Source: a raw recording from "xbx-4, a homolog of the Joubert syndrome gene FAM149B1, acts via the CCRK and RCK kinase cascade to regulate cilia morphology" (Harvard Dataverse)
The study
XBX-4 is the worm homolog of the Joubert syndrome protein FAM149B1. The authors filmed GFP-tagged XBX-4 in sensory cilia of live worms, wild type or mutant for dyf-18 (DYF-18 is the worm's CCRK kinase), and made kymographs to measure particle velocities. The deposit covers AWA, amphid (head) and phasmid (tail) cilia and includes recordings filed as not moving or discarded, so movement should not be assumed; how this file was classed is not stated.

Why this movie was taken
It is one of several dyf-18 mutant recordings of phasmid cilia in the tail, alongside wild-type ones. Grey is XBX-4::GFP, expressed from the xbx-4 promoter (promoter and tag order inferred from the file name). Dendrites and tissue autofluorescence may also appear. Single panel, one plane, one channel (488 nm); 261 frames, 0.302 s apart, 0 to 78.6 s; full field 512 x 512 px, 0.133 µm per pixel (about 68 µm across). Each frame averages 3 raw frames 100.7 ms apart, which may blur fast events. Light smoothing, fixed contrast with gamma 0.5 (brightest spots may clip); no bleach, drift or focus correction. No stimulus is recorded; age, immobilisation and orientation are unknown.

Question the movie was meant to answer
How is XBX-4::GFP distributed in phasmid cilia of a dyf-18 mutant, and does any of the signal move along them over time?

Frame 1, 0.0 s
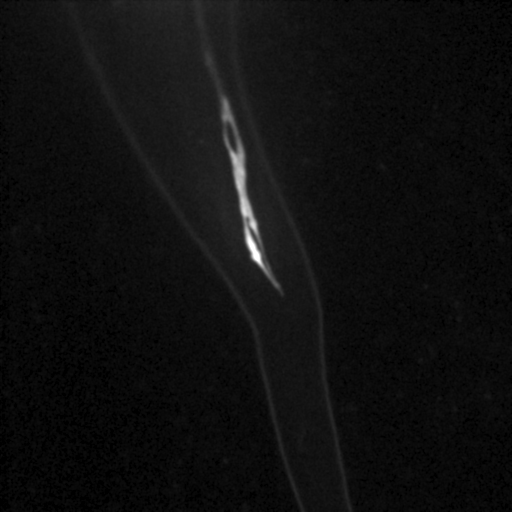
This is the tail of a worm tapering toward its tip, with the phasmid sense organ running along one side. In *C. elegans*, each phasmid holds the cilia of two chemosensory neurons, PHA and PHB. Their dendrites run back from cell bodies farther forward, and the cilia reach a pore in the cuticle. Kinesin motors normally carry intraflagellar transport trains outward along the axonemal microtubules, and dynein returns them. CCRK and MAK-family kinases tune this traffic and cilium length; in other studies, losing DYF-18 altered motor behaviour and lengthened cilia. The test here is where XBX-4 sits without DYF-18, and whether any of it travels.

XBX-4::GFP is concentrated in a narrow bundle continuing from a faint dendrite. The bundle parts into two strands, merges and parts again, as expected of paired, intertwining processes. Protein is densest near the posterior end, before a thin tapering tip, suggesting distal accumulation. The bright stretch spans roughly 27 µm, far beyond the usual 7–8 µm phasmid cilium, so the cilia may be elongated or the label may include distal dendrite; without a base marker, I cannot place the transition zone. Nor can one frame distinguish moving from stationary protein.

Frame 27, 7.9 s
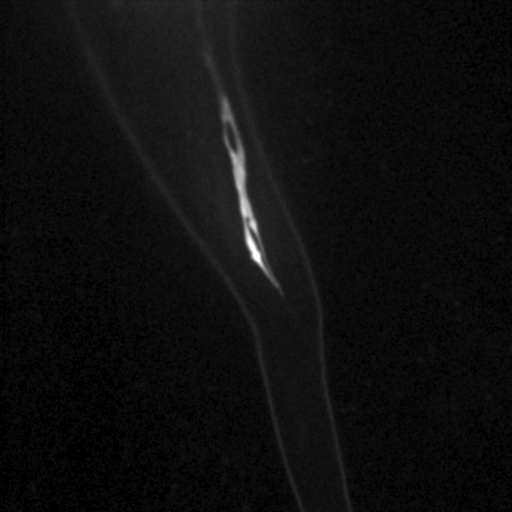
One distal cilium moves some of its XBX-4 slowly toward the tip while the overall distribution holds. Along the thin outer strand beside the dense distal segment, a patch roughly 10-15% brighter than the strand around it advances about 1.5 µm in these 7.9 s, near 0.2 µm/s. The strands part and rejoin at the same places, the tapering tip neither extends nor retracts, and the worm hardly shifts, so body movement does not explain the advance.

In other studies, transport trains in *C. elegans* cilia run at roughly 0.5–1.3 µm/s, so this is slower than ordinary intraflagellar transport. It could be cargo on slow or often-pausing motors, a cluster riding on the membrane, or a small travelling swelling. No patch can be followed along the strands around the proximal gap, where most XBX-4 is probably bound, balanced by exchange, or freely diffusing. The modest dimming, strongest in the proximal strands, is more likely bleaching or focus than export.

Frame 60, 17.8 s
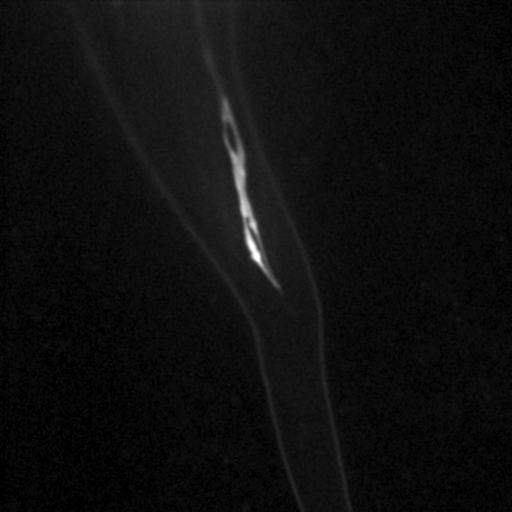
The outer distal cilium keeps carrying its XBX-4 patch toward the tip: the patch advances another 1.4 µm or so along the thin strand in these 10 s, about 0.14 µm/s, and stands up to a quarter above the strand around it. The rest of the bundle holds its pattern, with the strands parting and rejoining at the same places and the dense distal segment staying put. The thinnest part of the tip looks about half a micrometre shorter, but the bundle has dimmed as well, so faint label there has more likely dropped out of view than the cilium has retracted.

A train at typical IFT speeds would have crossed the whole thin strand in this time, so the patch is not an ordinary train at full speed. One-way progress over several micrometres argues against simple diffusion and for motor-driven or membrane-bound movement. Elsewhere, freely diffusing XBX-4 could also give a steady profile, brighter wherever a cilium is swollen or two overlap.

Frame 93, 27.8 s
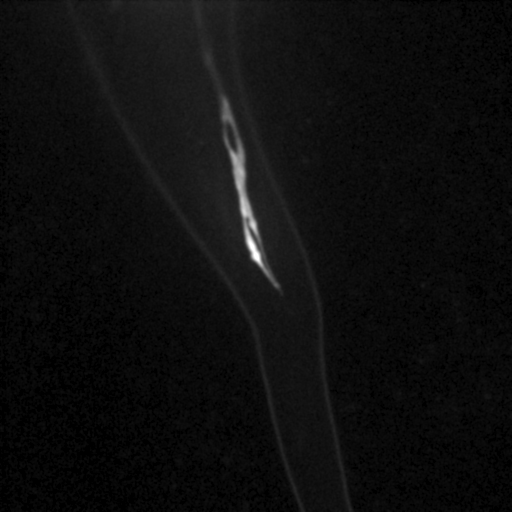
The outer distal cilium moves its XBX-4 patch on by about 2 µm, at roughly 0.2 µm/s, so it is now well past the dense segment of its neighbour and nearing the tapering tip. A second brightening appears where the thin strand leaves the bright bead at its proximal end, perhaps the next patch setting out. The main pattern does not change: the strands part and rejoin at the same points and the distal segment stays densest. The thin tip has not shortened further, which supports label fading in and out of detection, not axoneme loss.

In the faint dendrite, a brighter patch lies about 5 µm ahead of the bright stretch and has not clearly moved. At 26.0 s the strands around the proximal gap brighten by about a tenth in a single frame, too abruptly and over too great a length for delivery, so a small shift in depth is the better explanation.

Bound protein, balanced exchange or fast diffusion could hold the steady part of the pattern; photobleaching one segment would help separate them.

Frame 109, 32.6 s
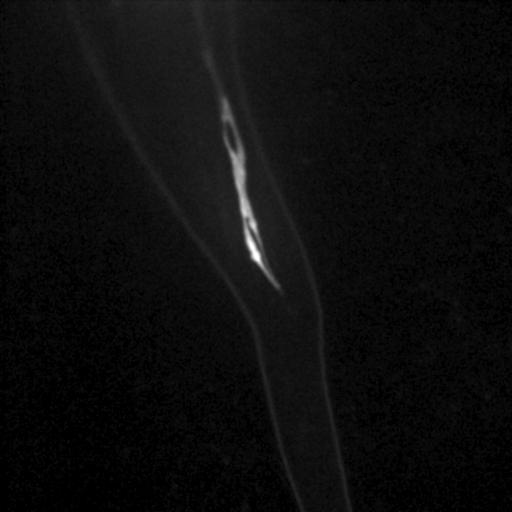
The outer distal cilium still carries XBX-4 tipward: the first patch gains about 0.7 µm and reaches the tapering end, while a second starts down the thin strand behind it, in these 4.8 s. Both move near 0.1-0.2 µm/s, so a train at typical IFT speed, covering about 2–6 µm, would have overtaken them. The other strands part and rejoin at the same points, with the distal segment still densest and no patch to follow along them.

The dendritic patch ahead of the bright stretch is no more distinct now and has not advanced, so XBX-4 is not visibly gathering there for delivery.

Very faint signal lies up to about 3 µm beyond the tapering tip, in line with it, and varies from frame to frame without steadily extending. One cilium probably continues there slightly out of focus or with little XBX-4. If so, the visible tip marks where label becomes detectable rather than where the axoneme ends.

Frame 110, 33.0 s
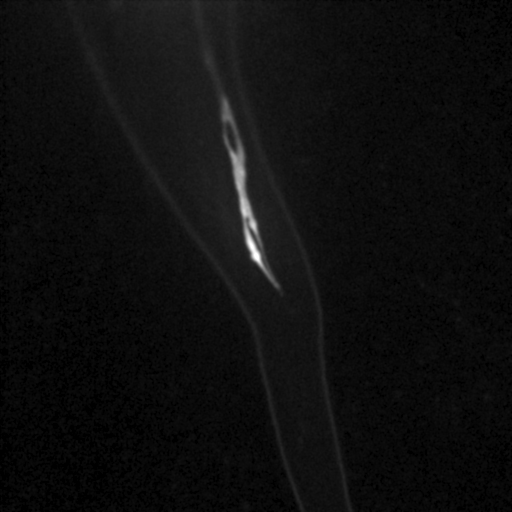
The cilia did not visibly change over this fraction of a second: XBX-4 keeps the same paired-strand pattern and remains densest in the distal segment. At typical IFT speeds a train would advance only about 0.15-0.4 µm, and the slow patches in the outer distal strand only about 0.05 µm, so this stillness says almost nothing about transport.

The faint signal beyond the tapering tip is a little weaker in this frame. A cilium is unlikely to lose about 3 µm of axoneme this quickly, so the change is better explained by label at the detection limit. Averaged over the preceding seconds, the signal forms a narrow line continuing from the tip, which favours a weakly labelled stretch of cilium over noise or scattered light. The dendritic patch ahead of the bright stretch has not advanced measurably, so it still gives no evidence of delivery.

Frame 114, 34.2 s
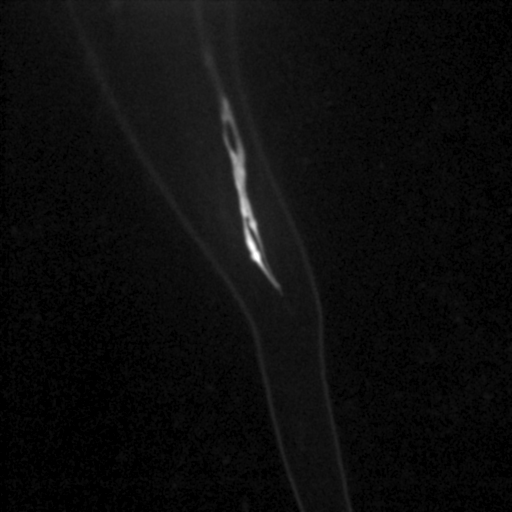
The cilia kept XBX-4 in the same places over these 1.2 s: both strands part and rejoin as before, the distal segment stays densest, and the tapering tip neither grows nor shortens. The dendritic patch ahead of the bright stretch has not advanced either.

This interval tests ordinary transport a little better than the last. At typical IFT speeds a train would cover about 0.6–1.6 µm, and a fast, bright one should shift visibly along the thin, separated strands, where less resident protein hides it. None can be followed there. The slow patches in the outer distal strand would gain only about 0.2 µm, too little to see in so short a step. Weakly loaded trains could still be missed, and the dense distal segment is a poor place to look because its signal may be clipped. For the static majority, bound protein, balanced exchange and rapid diffusion all remain possible.

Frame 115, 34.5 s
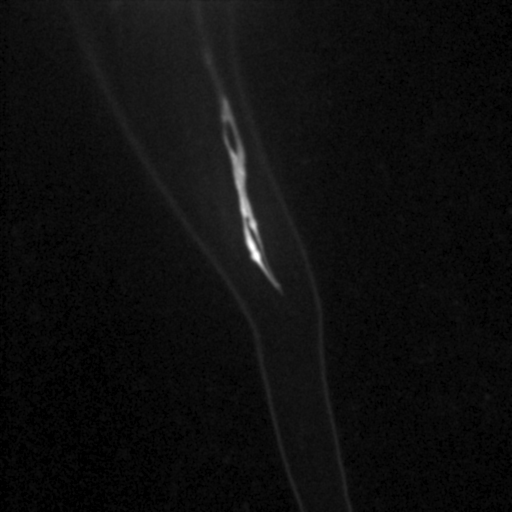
The cilia did not visibly change in this 0.3 s: XBX-4 keeps its paired-strand pattern, stays densest in the distal segment, and ends at the same tapering tip. At typical IFT speeds a train would advance only about 0.15–0.4 µm, roughly one to three pixels, so this interval cannot tell slow transport from none. Nor does it exclude diffusion, because individual XBX-4 molecules could exchange places within each cilium without altering the overall profile.

The dim background rises slightly both inside and outside the worm, so the change is in the recording rather than in XBX-4 abundance. Small fluctuations of this kind could make very faint label seem to come and go, which supports reading the earlier flicker beyond the tip as a detection limit rather than axoneme growth or loss. The dendritic patch has not advanced, so there is still no visible delivery toward the cilia.

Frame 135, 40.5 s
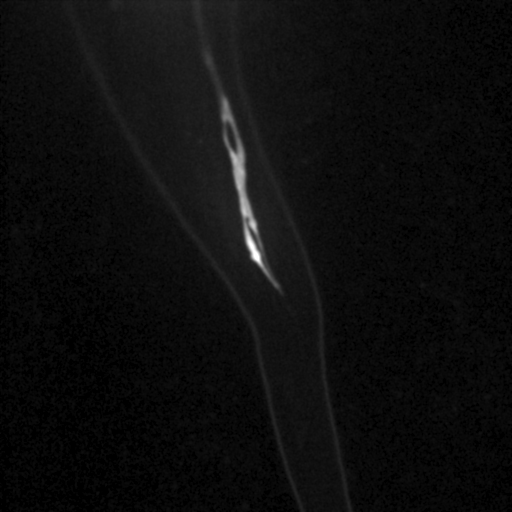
The tail shifts in depth near the end of this interval, while the outer distal cilium keeps moving XBX-4 toward its tip. At 39.0–39.3 s the dendrite and the strands around the proximal gap brighten by a third to a half within two frames, as the stretch just before the distal split dims by about a tenth and faint specks brighten in the tissue beside the gap. Change this sudden, in opposite directions in different places and including spots off the cilia, fits a small change of focus, not XBX-4 entering from the dendrite. The specks are perhaps autofluorescent granules.

Along the thin outer strand, the second patch advances about 0.9 µm in these 6 s, near 0.15 µm/s, and stands about a quarter above its surroundings. A train at typical IFT speeds would have covered about 3-8 µm; none is evident, although weak traffic could be hidden by resident protein.

Faint signal is again visible beyond the tapering tip, in line with it, so a weakly labelled or out-of-focus continuation is likely.

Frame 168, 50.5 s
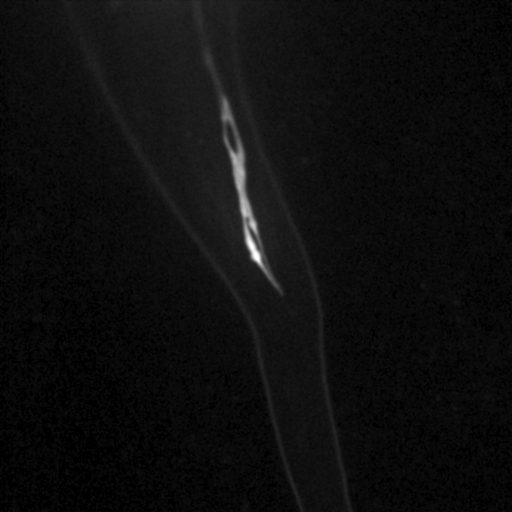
The outer distal cilium carries its XBX-4 patch about 1.6 µm farther toward the tip in these 10 s, near 0.16 µm/s, with a fainter patch following behind. The rest of the bundle keeps its arrangement: the strands part and rejoin where they did, the distal segment stays densest, and neither the tip nor the dendritic patch advances measurably. A train at typical IFT speeds would have covered about 5-13 µm, so the patch is again far slower than ordinary transport.

After 50 s, persistence says something about the distal accumulation. A freely diffusing excess would probably spread over a few micrometres within seconds to tens of seconds, so the dense segment is unlikely to be a passing bolus. Binding, continuing delivery balanced by loss, or a swollen or overlapping cilium could each maintain it, although clipping could hide small changes there.

The specks beside the proximal gap have faded somewhat and the proximal strands have dimmed by about a tenth, consistent with bleaching or a slight focus change. The signal beyond the tip is weaker but still in place.

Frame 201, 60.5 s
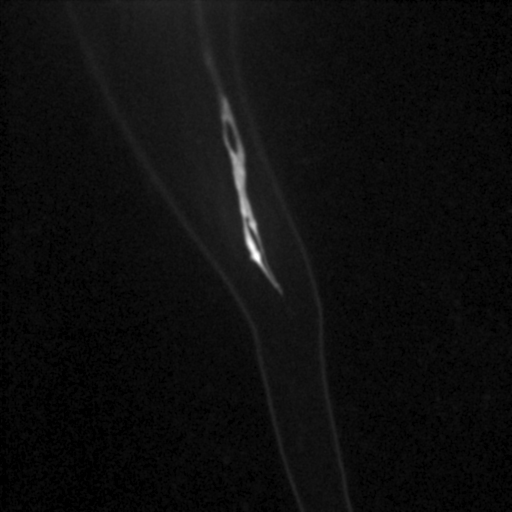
The outer distal cilium brings its XBX-4 patch to the tapering end: it travels about 3 µm along the thin strand in these 10 s, speeding up to about 0.28 µm/s after moving near 0.15 µm/s closer to the base of the strand. Faster movement farther out could mean a looser load, a change of motor or fewer obstacles, but the movie cannot say which. It remains slower than typical IFT, which would have covered about 5–13 µm.

Elsewhere the arrangement holds. The bundle dims modestly, including the saturated part of the distal segment, which fits gradual bleaching or a small focus change better than export. Nor does the proximal end brighten relative to the rest, so there is no visible sign of fresh protein arriving from the dendrite, although slow replacement would be hard to see this way.

The dendritic patch stays about 5–6 µm ahead of the bright stretch, as expected of a fixed pool or a bend in the dendrite. Very faint signal beyond the tip, in line with it, favours a weakly labelled continuation over noise.

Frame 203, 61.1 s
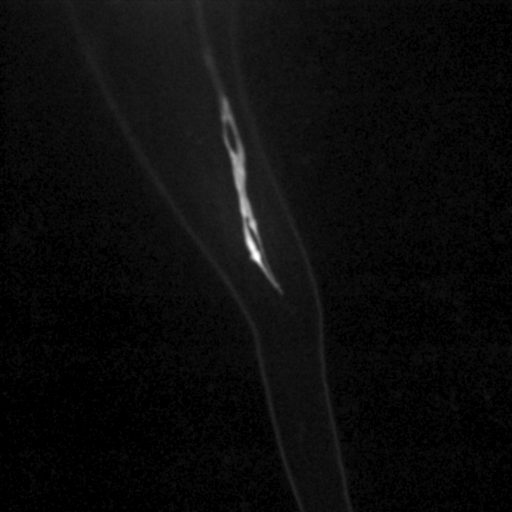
The cilia did not visibly change over these 0.6 s: XBX-4 keeps its paired-strand pattern, the distal segment stays densest, and neither the tapering tip nor the dendritic patch advances. A train at typical IFT speeds would have moved only about 0.3–0.8 µm. Even in the thin, separated strands, where a bright one would be easiest to see, none can be followed. The slow patches in the outer distal strand would move only about 0.1 µm, too little to judge, so the interval adds little to the longer comparisons.

The overall brightness of the bundle also holds, so the dimming noted at 60.5 s is not a rapid loss of XBX-4 from the cilia. The trace beyond the tip stays in line with it and is no weaker, so a weakly labelled continuation remains the better reading.

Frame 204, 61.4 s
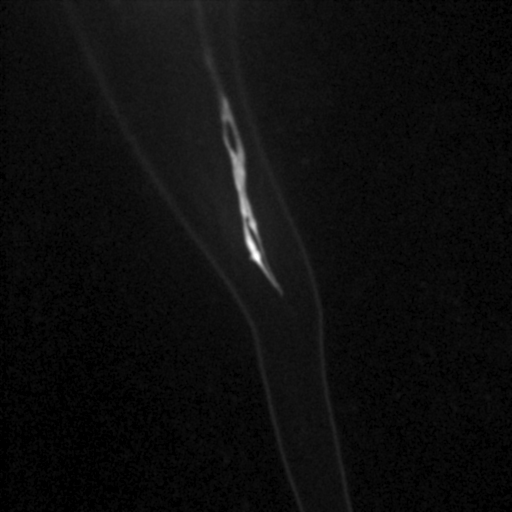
The cilia did not visibly change in this 0.3 s. XBX-4 keeps its paired-strand pattern, the distal segment stays densest, and neither the tapering tip nor the dendritic patch advances. At typical IFT speeds a train would move only about 0.15-0.4 µm, so this step cannot separate slow transport, rapid exchange or bound protein.

The only difference is a slight rise in dim signal, which also appears in the empty field outside the worm, so it comes from the recording rather than from XBX-4 entering the tail tissue. The display gamma exaggerates such small offsets where signal is weak, while the bright cilia look the same. The faint trace beyond the tip is harder to see against this raised background, so its coming and going from frame to frame says nothing about axoneme growth or loss.

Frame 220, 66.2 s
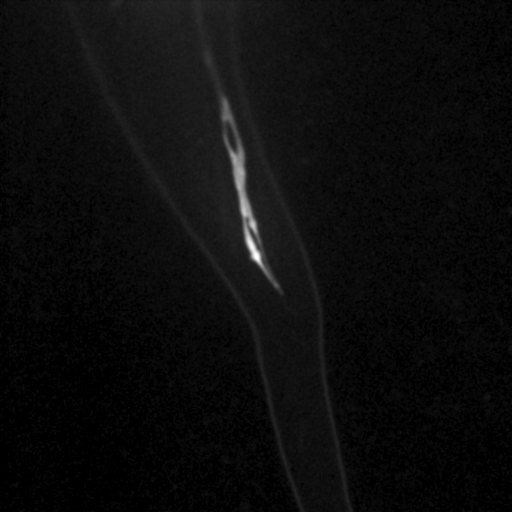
The outer distal cilium starts moving another XBX-4 patch tipward: over these 4.8 s it advances about 0.5 µm from the proximal end of the thin strand, near 0.1 µm/s. The strands part and rejoin at the same points, the distal segment stays densest, and neither the tapering tip nor the dendritic patch advances. A train at typical IFT speeds would have covered about 2-6 µm, yet no patch can be followed along the thin strands on either side of the proximal gap. Bright, fast XBX-4 trains therefore remain unsupported there, while weak traffic, balanced exchange and binding all stay possible.

The dim signal falls again, most clearly outside the worm, so this is a recording change rather than XBX-4 loss. The thin strand beside the dense distal segment looks slightly fainter overall, which fits bleaching, but the unevenness along it is at least partly XBX-4 being redistributed by slow movement. The trace beyond the tip is barely detectable in this frame.

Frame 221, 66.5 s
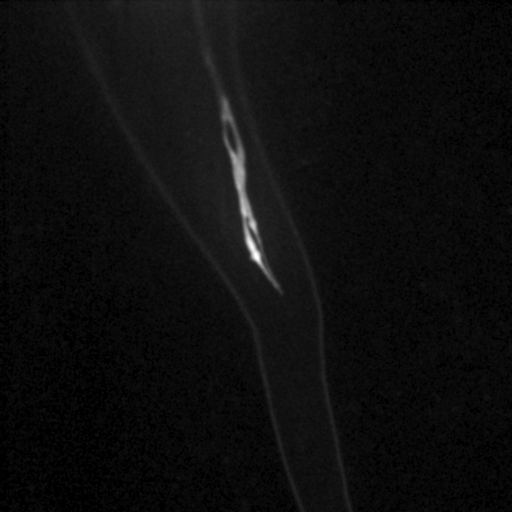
The cilia did not visibly change in this 0.3 s. XBX-4 keeps its paired-strand pattern, the distal segment stays densest, and neither the tapering tip nor the dendritic patch advances. A train at typical IFT speeds would have moved only about 0.15-0.4 µm and the slow distal patches far less, so this step cannot distinguish bound protein, rapid exchange and slow transport.

Dim signal rises slightly again, including in the empty field beside the worm where there are no cells, so it is a recording fluctuation and not XBX-4 spreading into the tail tissue. Because this background rises and falls within a fraction of a second while the bright cilia hold steady, small brightness differences between single frames should not be read as protein gain or loss. The patches in the thin outer strand keep their places across the two frames, so they are real concentrations of XBX-4 and not part of this fluctuation. The trace beyond the tip cannot be judged against this background.

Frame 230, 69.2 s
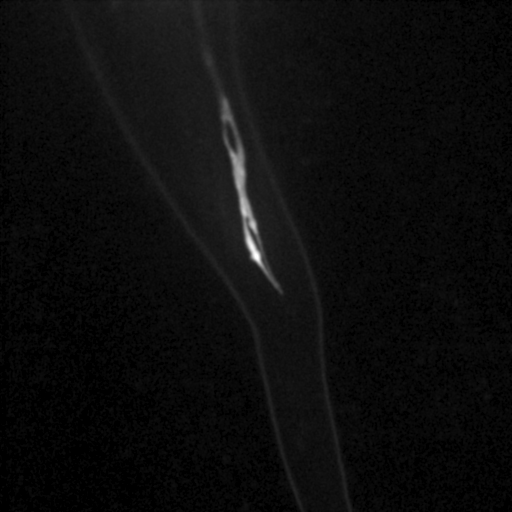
The cilia kept the main XBX-4 pattern over these 2.7 s: the strands part and rejoin as before, the distal segment stays densest, and the tapering tip neither grows nor shortens. In the outer distal strand the latest patch advances only a few tenths of a micrometre, in keeping with its slow tipward progress near 0.1 µm/s. At typical IFT speeds a train would have covered about 1.4-3.5 µm, yet at no point does a patch progress along the thin strands beside the proximal gap, outward or back. This argues against a bright train passing through there, but not against weak traffic hidden by resident protein or rapid exchange that leaves the profile unchanged.

The dendritic patch ahead of the bright stretch looks slightly more compact but has not advanced, so it gives no sign of delivery to the cilia; a small focus change is enough to explain it.

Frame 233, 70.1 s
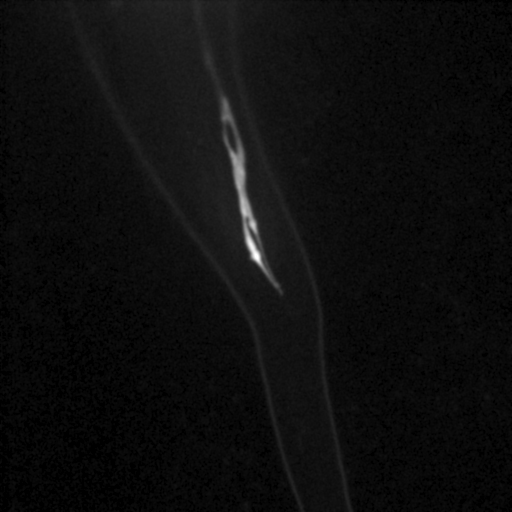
The cilia did not visibly change over these 0.9 s. XBX-4 keeps its paired-strand pattern and is still densest in the distal segment, and the tapering tip ends where it did. At typical IFT speeds a train would have moved about 0.5-1.2 µm, enough for a bright one to show against the thin strands around the proximal gap, but no patch shifts there in either direction. A strongly loaded train is therefore still not evident, while weak traffic, balanced exchange and stable binding all remain possible.

The dendritic patch has spread back into a more diffuse streak without advancing, so its compact look at 69.2 s was probably a passing focus or noise fluctuation, not XBX-4 gathering for delivery. Dim signal outside the worm again varies more than anything in the cilia, and reports nothing about the protein.

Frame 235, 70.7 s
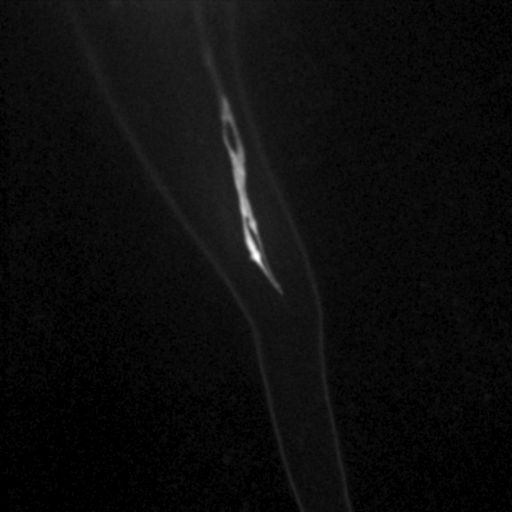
The cilia did not visibly change over these 0.6 s. XBX-4 keeps its paired-strand pattern, the distal segment stays densest, and the tapering tip neither grows nor shortens. A train at typical IFT speeds would have moved only about 0.3-0.8 µm, and no patch shifts by that much along the thin strands beside the proximal gap. So short a step adds little to the longer comparisons, and it leaves weak traffic, balanced exchange and stable binding equally possible.

The dendritic patch ahead of the bright stretch looks slightly tighter again but has not advanced. Having tightened, spread and tightened within about 1.5 s without moving toward the cilia, it behaves like a fixed feature near the edge of focus or the noise level, not XBX-4 cargo in transit.

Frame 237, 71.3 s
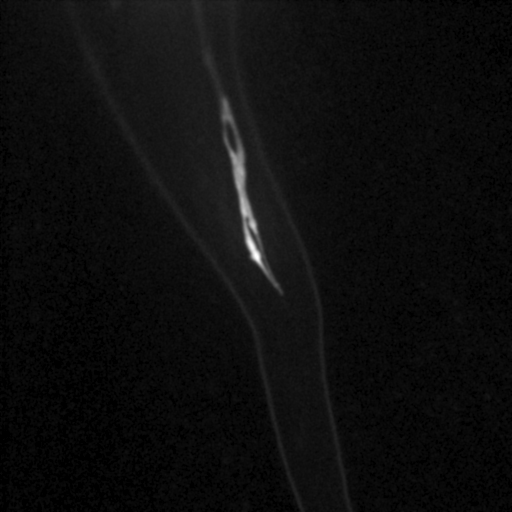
The cilia did not visibly change over these 0.6 s. XBX-4 keeps its paired-strand pattern, the distal segment stays densest, and the tip ends where it did. A train at typical IFT speeds would have moved only about 0.3-0.8 µm, and no patch shifts that far in either direction along the thin strands around the proximal gap. The step is too short to separate bound protein from balanced exchange, diffusion or weak traffic.

The dendritic patch ahead of the bright stretch blurs slightly into its streak again without advancing, as expected of a fixed feature near the detection limit. Dim signal rises both inside the tail and in the empty field outside it, so the rise is a recording fluctuation and not XBX-4 leaving the cilia for the surrounding tissue.

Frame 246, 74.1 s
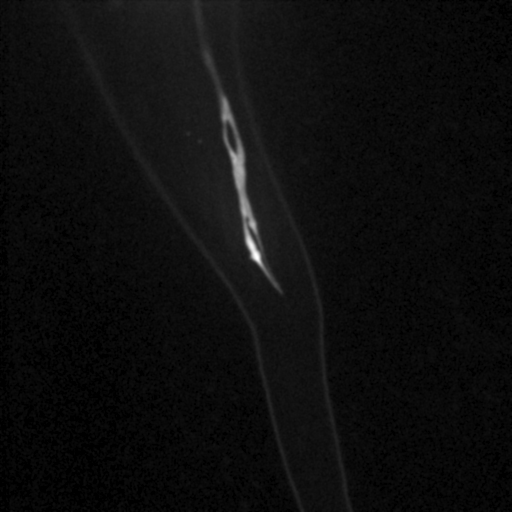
The tail shifts in depth in sudden steps, while the cilia keep XBX-4 in the same overall arrangement. At 72.2–72.5 s and again at 74.0 s the dendrite and the strands around the proximal gap brighten, by more than half in total, as the stretch just before the distal split and the tip dim by about a quarter and a tenth. The forward body outline softens, and two faint specks stand out in the tissue about 3-5 µm to the side of the gap. These changes occur together and within a frame or two, so focus explains them better than XBX-4 filling the dendrite or leaving the distal segment. The specks resemble those seen at 40.5 s, which suggests fixed, perhaps autofluorescent, granules passing in and out of focus.

At typical IFT speeds a train would have covered about 1.4-3.6 µm. Even with the proximal strands sharper, none can be followed along them or from the dendrite into the bundle. In the outer distal strand the slow patch gains a few tenths of a micrometre, though the focus change makes this short step hard to measure.

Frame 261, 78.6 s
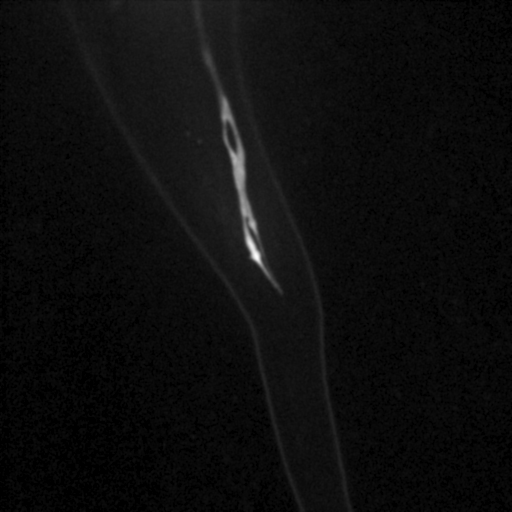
The cilia end the recording with the same framework of XBX-4: the paired strands part and rejoin at the same points, the distal segment stays densest, and the tapering tip has not measurably grown or shortened. A last focus step at 74.3 s brightens the dendrite and proximal strands again and dims the distal ones, so the changed balance between them is not protein moving backward. Over these 4.5 s a train at typical IFT speeds would have covered about 2-6 µm, yet none progresses along the crisp proximal strands, and the dendritic patch stays about 5-6 µm ahead of them. The faint specks beside the gap also keep their positions, supporting fixed granules.

After nearly 79 s, most XBX-4 in this dyf-18 mutant is a persistent, distally enriched pool, held by binding or balanced exchange. A small part is mobile: successive patches have crept tipward along the outer distal strand at roughly 0.1-0.3 µm/s, slower than ordinary IFT. What drives them is unknown. My notes called the whole bundle "cilia", but its proximal part may be distal dendrite.

